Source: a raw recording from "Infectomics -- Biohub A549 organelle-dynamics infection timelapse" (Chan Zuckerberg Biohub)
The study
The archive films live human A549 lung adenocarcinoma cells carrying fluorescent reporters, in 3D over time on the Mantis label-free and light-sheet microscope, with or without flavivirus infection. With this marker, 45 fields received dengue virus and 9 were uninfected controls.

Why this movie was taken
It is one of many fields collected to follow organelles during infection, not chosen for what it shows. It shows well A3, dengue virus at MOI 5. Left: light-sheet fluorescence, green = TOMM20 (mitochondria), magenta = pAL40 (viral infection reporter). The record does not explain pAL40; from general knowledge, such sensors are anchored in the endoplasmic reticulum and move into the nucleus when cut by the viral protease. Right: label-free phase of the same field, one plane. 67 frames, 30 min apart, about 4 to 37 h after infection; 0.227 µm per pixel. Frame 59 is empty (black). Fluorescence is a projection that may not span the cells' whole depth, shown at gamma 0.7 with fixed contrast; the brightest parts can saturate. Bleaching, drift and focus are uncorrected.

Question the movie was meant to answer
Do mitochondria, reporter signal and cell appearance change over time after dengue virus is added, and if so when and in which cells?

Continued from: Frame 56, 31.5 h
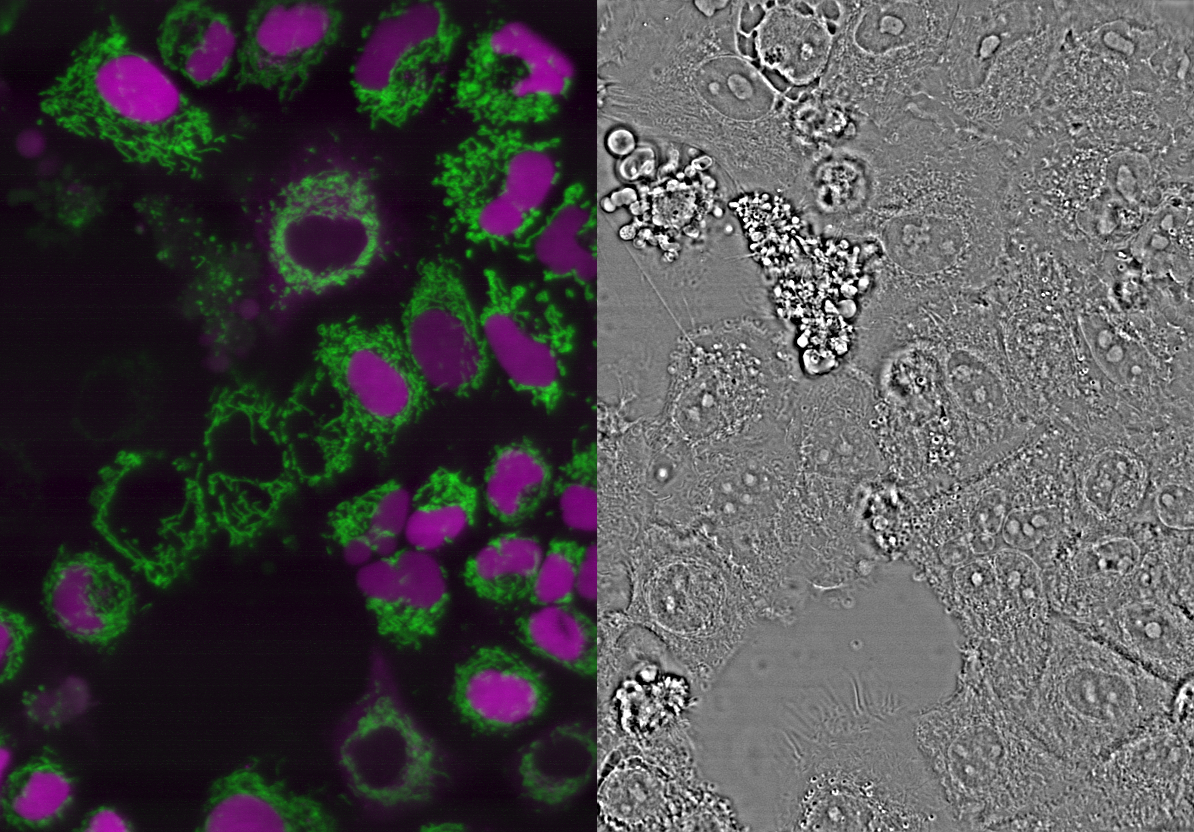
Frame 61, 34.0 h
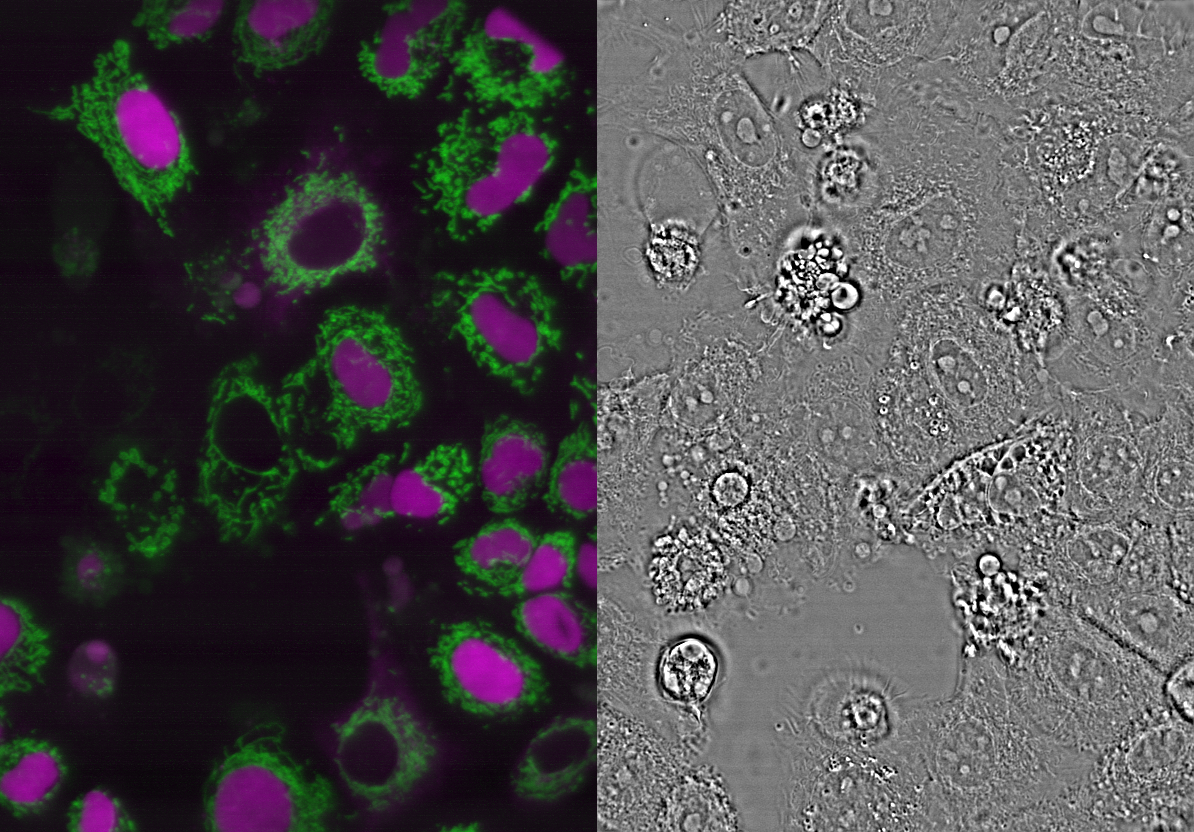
Death is accelerating among cells with probable dengue protease activity: three more collapse. The switched cell beside the central survivor is intact at 31.5 h, but by 32 h it is a blebbing mass with shrunken nuclear signal and few mitochondria, and its TOMM20 then fades. Two others, bordering the gap, keep both signals at 32.5 h and are blebbing masses with faint remnants by 33.5 h. This again fits apoptosis.

Above the gap, two adjoining switched cells, probably the sisters born at 17.5 h, contract into a wedge with vacuole-like spaces by 33.5 h. In the right-hand sister, the dense mitochondrial network of 31.5 h has broken into separate beads and small rings, without rounding and with the nucleus still filled. This is the clearest mitochondrial change in a switched cell so far. Vacuole-like spaces preceded an earlier collapse, so these cells may be close to death.

The older remnant at the upper left puffs out a smooth balloon by 33.5 h, with hazy TOMM20-channel signal nearby, probably secondary necrosis as its membrane fails.

One pAL40-poor cell's long mitochondria break into short pieces around a smaller clearing by 33.5 h. This suggests stress, but not necessarily infection. The broad cell still excludes the sensor and keeps its dense mitochondrial network.

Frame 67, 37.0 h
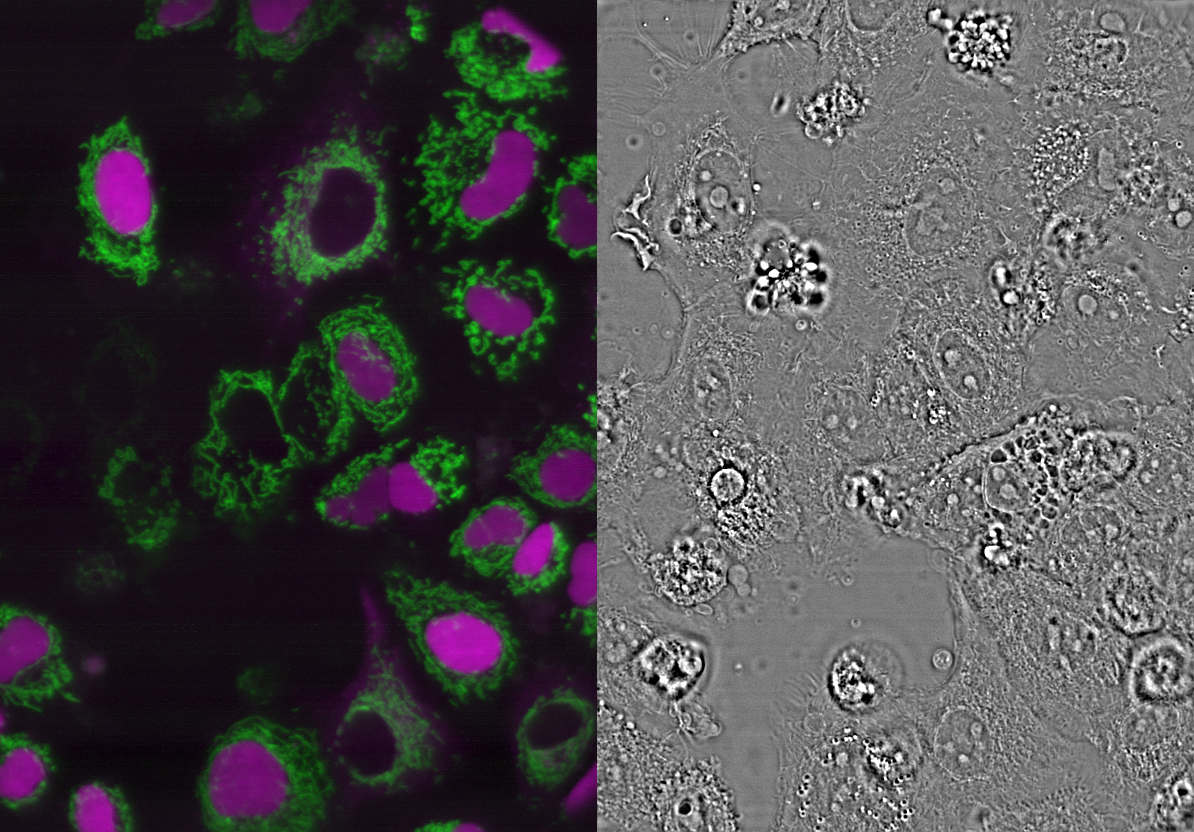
Death keeps selecting cells with probable dengue protease activity: three more collapse. The one right of the vacuolated wedge is a blebbing mass by 35 h, one at the top by 35.5 h and one at the right edge by 36 h. Each loses nuclear pAL40 and most TOMM20 within an hour or so, again fitting apoptosis. The top cell is one whose vacuole-like border had resolved by 31 h, so recovery of its outline was not lasting rescue.

Both cells of the wedge survive to 37 h with nuclear pAL40. The right-hand one is crowded with vacuole-like spaces and its mitochondria stay as separate beads and rings, while the left-hand one largely loses its spaces. ER or endosomal swelling may therefore be tolerated for hours, but it does not predict the time of death. The upper-left remnant's balloon collapses by 35 h and its haze disappears, supporting membrane rupture.

The central survivor keeps threadlike mitochondria despite its filled nucleus. Three cells, including the broad one, still exclude the sensor from their nuclei and keep dense networks, so infection or switching remains uneven. Two uninfected fields of the same experiment show no comparable nuclear filling or wave of collapses, which makes dengue the likely cause, though not proven cell by cell.

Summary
Dengue makes its polyprotein at the ER, where the viral protease probably cuts pAL40 and frees its fluorescent part to enter nuclei. At 4 h these A549 cells have mainly cytoplasmic pAL40 and mostly threadlike TOMM20-labelled mitochondria. Nuclear pAL40 first rises clearly in some cells between 7 and 8 h and keeps climbing, then fills others, including the multinucleate cell (from about 10.5 h), the central puncta-bearing cell (by 12 to 12.5 h) and a lower-left daughter pair (by 19.5 h). A similar ER-anchored sensor also began entering nuclei at about 8 h after dengue infection (PMC9640912).

Switched cells keep dividing from 13 to 24 h. Mitosis briefly fragments their mitochondria and disperses pAL40; both recover in most daughters. Abrupt blebbing collapses, probably apoptosis, begin among switched cells at about 22.5 h and cluster from 30 to 36 h. At 37 h, survivors include switched cells, cells that exclude the sensor, and reporter-poor cells.

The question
The movie answers partly. Reporter signal clearly changes: 4, 8, 9.5, 15 and 24 h show nuclear filling spreading unevenly, with three cells still excluding pAL40 at 37 h. In two uninfected fields of the same experiment pAL40 stays out of nuclei to 37 h, which supports infection as the cause of filling. Mitochondria change less consistently: one switched cell's network breaks into beads and rings between 31.5 and 33.5 h, and some at the right have short rods, but in at least one of these the short form dates from around its division at 14 h. Others, such as the central survivor, keep threads. Cell appearance changes late, through vacuole-like spaces (from 28 h) and collapse, mostly among switched cells in the last third; the two uninfected fields show only isolated dead cells in the frames examined. Reporter-poor cells in the infected field also die, and one fragments its mitochondria. Without a direct viral stain, dengue remains the probable cause, and protease cleavage is inferred from a reporter the record does not explain.

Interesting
1. Probable protease activity does not block division. Switched cells divide repeatedly, and daughters regain nuclear pAL40 within about an hour, so both may inherit cleaved sensor and replication sites. I am confident about division, but unsure about inheritance. Lineage tracking with a chromosome marker and staining daughters for NS3 and double-stranded RNA would test it.

2. A switched, many-lobed nucleus spills its pAL40 through a flat, unrounded cell at 15 h and has it back by 15.5 h, probably rupture and resealing of the envelope. Dengue protease cuts nuclear pore proteins in other work (PMC7354628), but nuclear shape alone could explain it. A marker that gathers at envelope tears, filmed every minute in infected and uninfected cells, would tell.

3. Three cells with visible pAL40 still exclude it at 37 h and keep dense mitochondrial networks beside switched neighbours. They could be uninfected, protected by interferon, or slow to switch. Exclusion is clear, its cause unknown. Staining for viral RNA and an interferon-response protein, or blocking JAK signalling, would separate these.

4. Collapse is not timed by mitochondrial shortening or vacuolation. The multinucleate cell kept threads until shortly before it collapsed; a vacuolated cell at the top lost its spaces by 31 h yet died by 35.5 h; the vacuolated wedge survived to 37 h. Death may therefore follow a separate trigger. I am moderately sure, from few cells. Live caspase and ER markers, with caspase and protease inhibitors and uninfected controls, would test this.

